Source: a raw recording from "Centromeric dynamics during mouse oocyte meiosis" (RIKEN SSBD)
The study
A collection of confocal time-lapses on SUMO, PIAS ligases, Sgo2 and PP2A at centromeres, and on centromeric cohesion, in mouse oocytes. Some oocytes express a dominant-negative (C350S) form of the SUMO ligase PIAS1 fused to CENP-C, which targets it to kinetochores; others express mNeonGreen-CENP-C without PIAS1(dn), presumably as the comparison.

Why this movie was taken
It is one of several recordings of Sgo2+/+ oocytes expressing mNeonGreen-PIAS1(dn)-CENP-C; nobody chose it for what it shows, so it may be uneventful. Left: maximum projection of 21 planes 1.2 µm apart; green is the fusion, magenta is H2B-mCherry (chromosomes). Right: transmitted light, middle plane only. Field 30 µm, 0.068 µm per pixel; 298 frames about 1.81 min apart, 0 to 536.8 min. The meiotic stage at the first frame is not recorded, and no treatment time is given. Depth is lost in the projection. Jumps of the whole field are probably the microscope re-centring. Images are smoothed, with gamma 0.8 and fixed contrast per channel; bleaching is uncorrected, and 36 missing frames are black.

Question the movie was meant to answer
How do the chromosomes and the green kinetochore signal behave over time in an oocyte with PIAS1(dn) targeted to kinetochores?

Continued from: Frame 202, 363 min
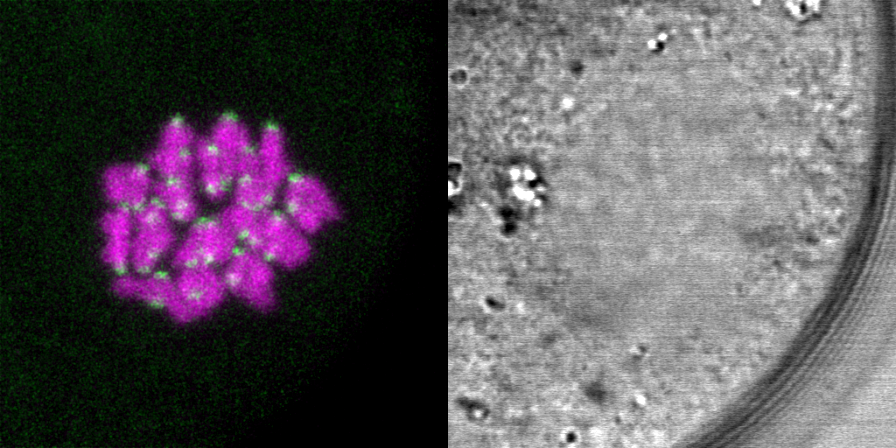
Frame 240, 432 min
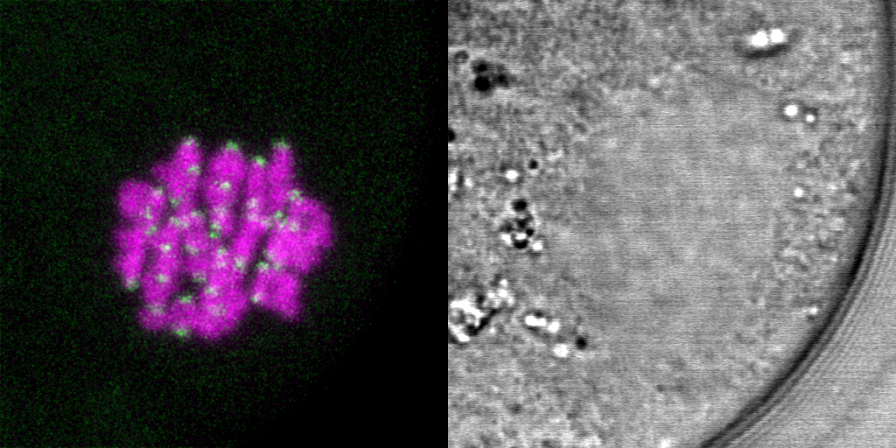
The oocyte keeps its bivalents bioriented and its homologues joined while the plate settles into a steadier oblique view. From 374 min the slim bivalents lie mostly parallel, with PIAS1(dn)-CENP-C at their opposing ends about 3–5 µm apart. Many swing together by roughly 25° by 408 min and largely back by 432 min, so the wobble of the spindle axis, or rolling of the cell, continues.

The rounded rim bivalent that stands out toward the cortex at 374 min lies against its neighbours by 408 min, through sliding or tilt. The cleft at 408 min runs along the bivalents' axes. Separating homologues would open a gap across those axes, so this is a space between neighbours and not anaphase.

The chromosomes do not approach the cortex. In other work, untreated mouse oocytes complete meiosis I within about 11 h of nuclear envelope breakdown (PMC4659839). Three other PIAS1(dn)-CENP-C oocytes recorded in this session began anaphase I at about 34, 45 and 249 min, so this oocyte is probably late for its session, and the fusion alone does not impose an arrest.

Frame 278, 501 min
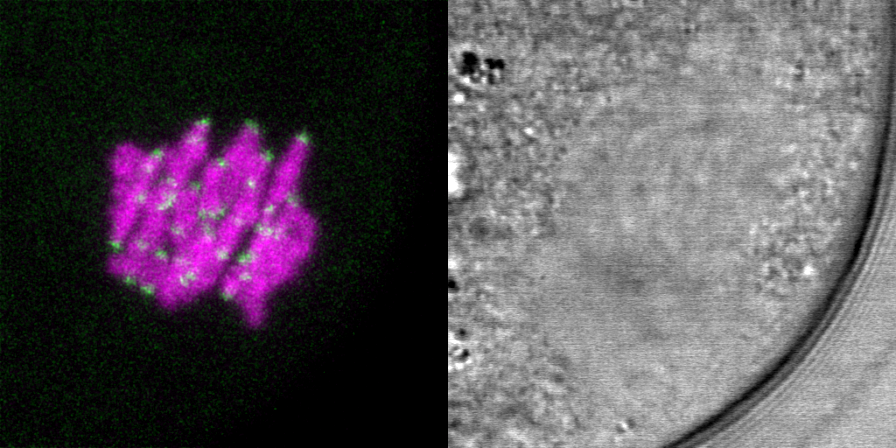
The homologues remain joined under bipolar tension, and the plate rocks instead of entering anaphase. Most slim bivalents swing together by about 25° by 443 min, return to near their original direction by 466–477 min, and swing the same way again by 501 min. Such shared, reversible motion fits a wobbling spindle axis or a rolling oocyte. PIAS1(dn)-CENP-C still caps bivalent tips on both poleward sides, so biorientation persists.

On the cortex-facing flank, a squarish bivalent shows a narrow arm extending beyond its kinetochores by about 450 min, probably as it turns. The gap between it and its large rounded neighbour closes after 466 min. The long cleft at 501 min runs along the bivalents' axes, so it is again a space between neighbours.

The nearest bivalents stay about 5–6 µm from the cortex, without net migration. More than eight hours without anaphase strengthens the case for a late or stalled metaphase I. All three sibling oocytes recorded with the same fusion had divided by about 250 min, so PIAS1(dn) at kinetochores is not sufficient for this stall, whose cause remains unknown.

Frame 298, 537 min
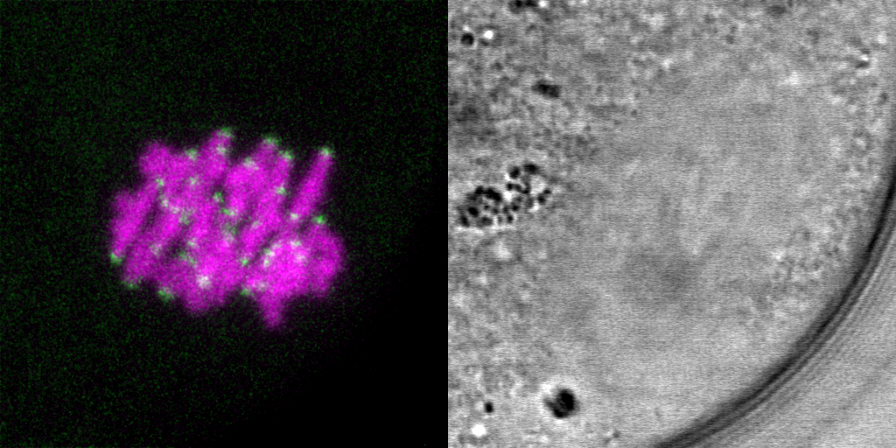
The recording ends with the oocyte still in a metaphase-like state, its homologues joined and its plate rocking, with no anaphase I. Most slim bivalents swing together by only about 10°, less than in the previous interval. The array broadens from about 14 to 16 µm, as it would if it were tilting.

The gap between the squarish bivalent and its large rounded neighbour reopens by 506 min and is closed again by about 531 min, so its closure before 501 min was not a lasting change. On the far flank, a slim bivalent emerges from beside a rounded one by 531 min, probably unmasked by tilt. Its poleward tip still carries PIAS1(dn)-CENP-C.

The bivalent nearest the cortex ends about 1.5 µm closer to it, but the centre of the group moves by less than 1 µm, so the broadening of the array explains this better than spindle migration. Over nearly nine hours, PIAS1(dn) at kinetochores neither prevents biorientation nor visibly breaks cohesion. Centromeric protection remains untested here, because arm cohesin was never visibly released.

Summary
In meiosis I, microtubules pull homologous kinetochores toward opposite poles, while crossovers and arm cohesin hold each bivalent together until separase acts. This oocyte stays in that balanced state throughout. At 0 min, about twenty condensed bivalents already carry PIAS1(dn)-CENP-C at opposing kinetochores. The rosette at 25–33 min showed that much of the apparent early misalignment was an obliquely viewed plate. Single bivalents still moved on and off the band between 60 and 94 min. By about 99 min the plate was more even, probably through some real congression, so late prometaphase likely gave way to metaphase I. From 83 to 186 min a granule-free zone ran from the plate toward the cortex, so one spindle pole may lie near it.

The plate repeatedly turned between side-on and end-on views: rosette-like at 199 min, nearly end-on around 304 min, oblique at 343 min. Shared swings of bivalent axes fit spindle wobble or whole-oocyte rolling. Gaps opened and closed between intact bivalents. By 537 min there was no anaphase I, polar body or convincing approach of the chromosomes to the cortex.

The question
The movie answers the question partly. Bivalents align and stay bioriented, and homologues remain joined for nearly nine hours (0, 99, 199, 343 and 537 min). PIAS1(dn)-CENP-C stays at kinetochores; its spots fade slowly by about a quarter, already visible by 90 min. Two CENP-C oocytes without PIAS1(dn) fade at least as fast, so bleaching or slow turnover explains this without a PIAS1(dn) effect. Targeted PIAS1(dn) allows biorientation here and causes no visible loss of cohesion. The missing anaphase is unusual: three sibling PIAS1(dn) oocytes began anaphase I at about 34, 45 and 249 min, and two CENP-C oocytes at about 224 and 240 min. The fusion is therefore not sufficient for arrest. This oocyte is probably late or stalled, but unmatched starting stages and possible imaging stress leave the cause open. Segregation and centromeric protection go untested in this cell.

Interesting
1. Chunky bivalents form the plate's rim, with arms outward and kinetochores inward, around slimmer ones (199 min). A CENP-C oocyte shows much the same rosette, so it does not depend on PIAS1(dn). Other work reports that chromosomes in the inner region of the oocyte spindle are stretched more strongly than outer ones (PMC12457643), which would fit the wider kinetochore pairs inside. Spindle forces or crowding may sort bivalents by size. Unprojected 3D tracking and reduced chromokinesin activity could test this.

2. The plate keeps changing orientation while its chromosomes stay about 4–6 µm from the cortex (199 to 537 min). The spindle may be weakly anchored, or the oocyte may simply roll; a CENP-C oocyte also turned from side-on to end-on, so turning alone is not specific to PIAS1(dn). Labelled spindle poles, actin and fixed cortical markers would separate these.

3. H2B-mCherry on chromosomes stays level until about 230 min, then brightens by roughly 30% by 500 min, while the kinetochore signal fades. Continued H2B-mCherry loading could coexist with bleaching of the fusion, but a change in depth or overlap could also brighten the chromosomes. I am moderately sure of the opposite trends and unsure of their cause. Summed 3D intensities, photobleaching recovery and sparser imaging would test them.

